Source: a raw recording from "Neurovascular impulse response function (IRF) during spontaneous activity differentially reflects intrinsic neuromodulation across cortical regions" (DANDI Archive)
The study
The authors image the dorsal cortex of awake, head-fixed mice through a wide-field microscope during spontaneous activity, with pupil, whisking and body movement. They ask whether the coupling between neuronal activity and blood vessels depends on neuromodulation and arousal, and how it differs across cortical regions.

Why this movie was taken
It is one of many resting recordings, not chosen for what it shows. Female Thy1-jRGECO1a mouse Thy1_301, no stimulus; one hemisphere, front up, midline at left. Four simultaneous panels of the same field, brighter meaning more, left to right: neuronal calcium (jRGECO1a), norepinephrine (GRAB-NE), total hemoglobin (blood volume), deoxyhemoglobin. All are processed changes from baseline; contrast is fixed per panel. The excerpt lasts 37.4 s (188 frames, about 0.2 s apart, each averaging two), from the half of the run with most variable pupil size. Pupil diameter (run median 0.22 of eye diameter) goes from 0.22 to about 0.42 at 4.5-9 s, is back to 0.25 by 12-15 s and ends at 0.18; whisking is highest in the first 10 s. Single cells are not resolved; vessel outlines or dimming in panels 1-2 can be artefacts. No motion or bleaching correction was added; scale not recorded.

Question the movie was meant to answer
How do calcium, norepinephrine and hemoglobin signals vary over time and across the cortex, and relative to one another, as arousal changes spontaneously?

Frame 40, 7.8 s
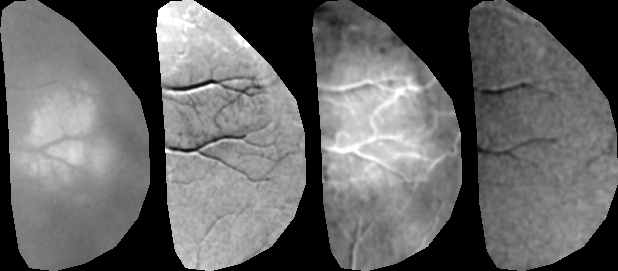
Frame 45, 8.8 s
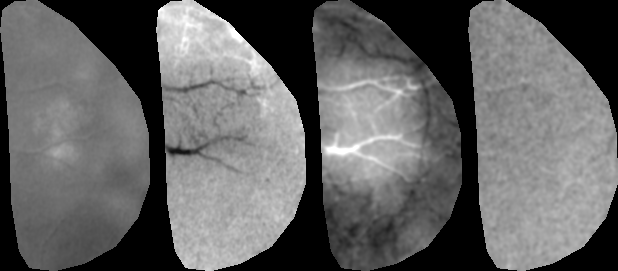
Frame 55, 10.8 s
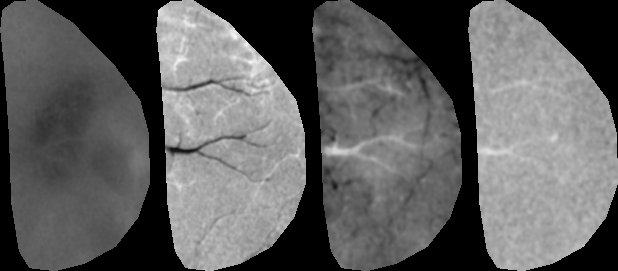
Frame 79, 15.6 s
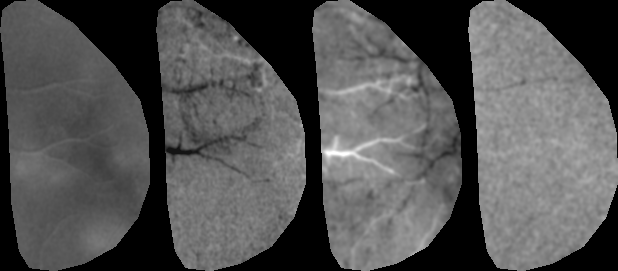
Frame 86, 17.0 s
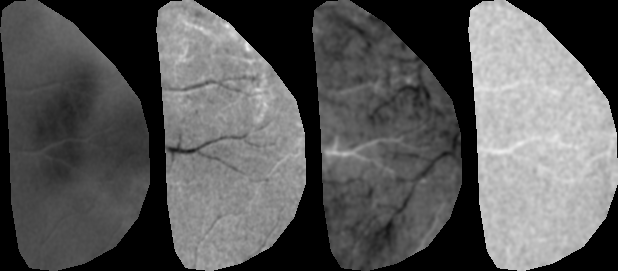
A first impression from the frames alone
A long lateral vessel, possibly a connecting arteriole, keeps its own slow timing and later reverses sign. Seen: a thin line is darker than adjacent tissue at 7.4 s, while nearby branches are still full. It stays dark in the sampled frames to about 16 s, including 13.8-14.8 s when surrounding tissue refills. A line on about the same course looks faintly bright at 30.8-31.2, 34.0 and 37.4 s. The notes do not describe it. Known: pial arterioles of neighbouring territories are joined by collaterals, and noradrenergic receptors constrict pial arterioles. Inference: this may be a collateral whose tone follows a slow arousal-related signal, or opposing pressures from the two trees, rather than the 3-5 s swings. A vein with slow volume change, or two nearby vessels, is also possible.

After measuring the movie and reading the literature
One surface vessel looks dark after arousal
In one recording, after the mouse's pupil widened, one thin front-to-back vessel at the side of the brain looked emptier than the tissue beside it for about 15 seconds and later slightly fuller; whether it belongs to the brain's outer covering, whose vessels are known to narrow when mice run, or to the brain surface could not be tested.

What cannot be tested comes first. Vessel layer, artery or vein, diameter and the role of norepinephrine need raw reflectance, depth, flow or pharmacology, and the time course needs more than one arousal event. The explanation below is therefore inferred.

What is seen is sound. One thin line along lateral cortex falls to -0.57 uM against its flanks at 9-11 s and first returns to zero near 17.5 s over most of its length. It later becomes brighter than its flanks on the same course, in four of five segments; the anterior piece stays dark. Darkening begins near 4 s, before the first reader's start. Averaging, smoothing, clipping or excerpting could not draw it, though the baseline decides where zero lies.

The contrast follows pupil by about 2.4 s (r -0.79, detrended -0.61), but only weakly in the later part (-0.37). Among ridge segments found automatically, this vessel is the only one of 17 in its movie with such a relation, and none of 59 in three other movies has it. A similar line picked by eye in the same mouse reaches -0.69, but only -0.27 after detrending. So it is one vessel in one event.

The timing is not its own. Absolute hemoglobin in the vessel follows tissue (r 0.96) and even rises early, by less than in the flanks. What stands out is the sign of a slow offset.

The first reader's collateral is possible and not favoured. A dilating branch crosses the line, which is dark on both sides (one clear crossing), and the line is uncorrelated with either arterial tree. Flat deoxyhemoglobin argues against a vein but is weak evidence in so thin a vessel. My best guess, at about 50%, is a dural vessel: most dural vessels constrict when mice run while pial vessels dilate, wide-field hemoglobin falls in meningeal veins, and this lab's windows appear to keep the dura. Against it stand the lack of similar vessels in the automatic search, the flat deoxyhemoglobin if it were a vein, and the late rise, which published meningeal veins lack. A pial vein gets 20% and a pial collateral 17%.

The nearest paper I opened is the Gao and Drew abstract. What would be left as new is a pupil-linked course at rest with a late rise, from one vessel. The record does not mention it, and the paper was not found. The useful point is a caution: dark lines in cortical blood-volume maps during arousal need not be cortical vessels constricted by norepinephrine.

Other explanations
1) Pial vein emptied passively or compressed: about 0.2. For: crosses an arteriole-like branch, slow course. Against: flat HbR, r 0.14 with the midline vein's HbR; midline veins gain HbT then. HbR volume and oxygenation effects may cancel, so not excluded.
2) Pial collateral constricted by norepinephrine, the first reader's reading: about 0.17. For: HbR-neutral; lies between two arterial territories; alone of its kind in the automatic search. Against: one branch crosses without visible joining. Norepinephrine's role is untested: the NE panel on the line mirrors hemoglobin absorption.
3) Pial arteriole under opposing pressure from the two trees: about 0.05. Against: r -0.19 and -0.07 with them.
4) Artefact of motion, flank gradient or processing: about 0.04. Against: symmetric dip at 0 px in frames 30-80; absent from shifted paths. For: antisymmetric part correlates r 0.50, and the weak dip in frames 80-120 sits at 1 px.
5) Two different vessels, dark and bright: about 0.04 for rows 106-160. A lateral branch meets the line at rows 130-140, but at rows 106-130 it lies several px lateral while the bright line is at 0 px.

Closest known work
Nearest: PMC4181491 (opened; Gao and Drew abstract): two-photon in awake mice; a majority of dural vessels constrict in locomotion (29 vessels in 11 mice, -11.2%), 8 did not respond, 3 dilated; all pial vessels dilated. Same: sign opposite to pial arterioles in an awake mouse. Differs: identified layer, measured diameter, locomotion. Left as new, if the vessel is dural: a pupil-linked course at rest and a late rise above flanks, in one vessel and one event.
PMC11931294 (opened, selected passages): wide-field optical spectroscopy; HbT falls in meningeal and draining veins at locomotion onset and meningeal HbT does not exceed baseline later. Differs: locomotion, veins, no late rise.
PMC4764666 (Gao and Drew 2016): not in the open collection; known only by citation.
PMC11177117 and PMC7862556 (opened, selected passages): methods for the imaging system and windows.

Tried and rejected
The first trace in rec_16124037 followed a bright neighbouring path because of a sign error in the route cost; its r +0.81 is discarded and replaced by checks. A slow component special to this vessel: rejected. 'The vessel loses blood', in my first draft: withdrawn, since absolute HbT rose early. 'A family of such vessels': withdrawn after 1 of 76 automatic segments. Vein or artery from HbR alone: underpowered. NE-panel contrast: not used. Whole-frame registration: not possible on change-from-baseline frames; offset and symmetry tests used instead. First script failed on syntax.
Could the processing make it? Averaging two frames, 1.5 px smoothing and excerpting cannot draw a 15 s line that stays on one course; clipping on the path is 0.04% or less. The choice of baseline could shift where zero falls, and so whether the late phase counts as a reversal, but not the change of about 0.9 uM between the phases. The excerpt gives only one arousal event.

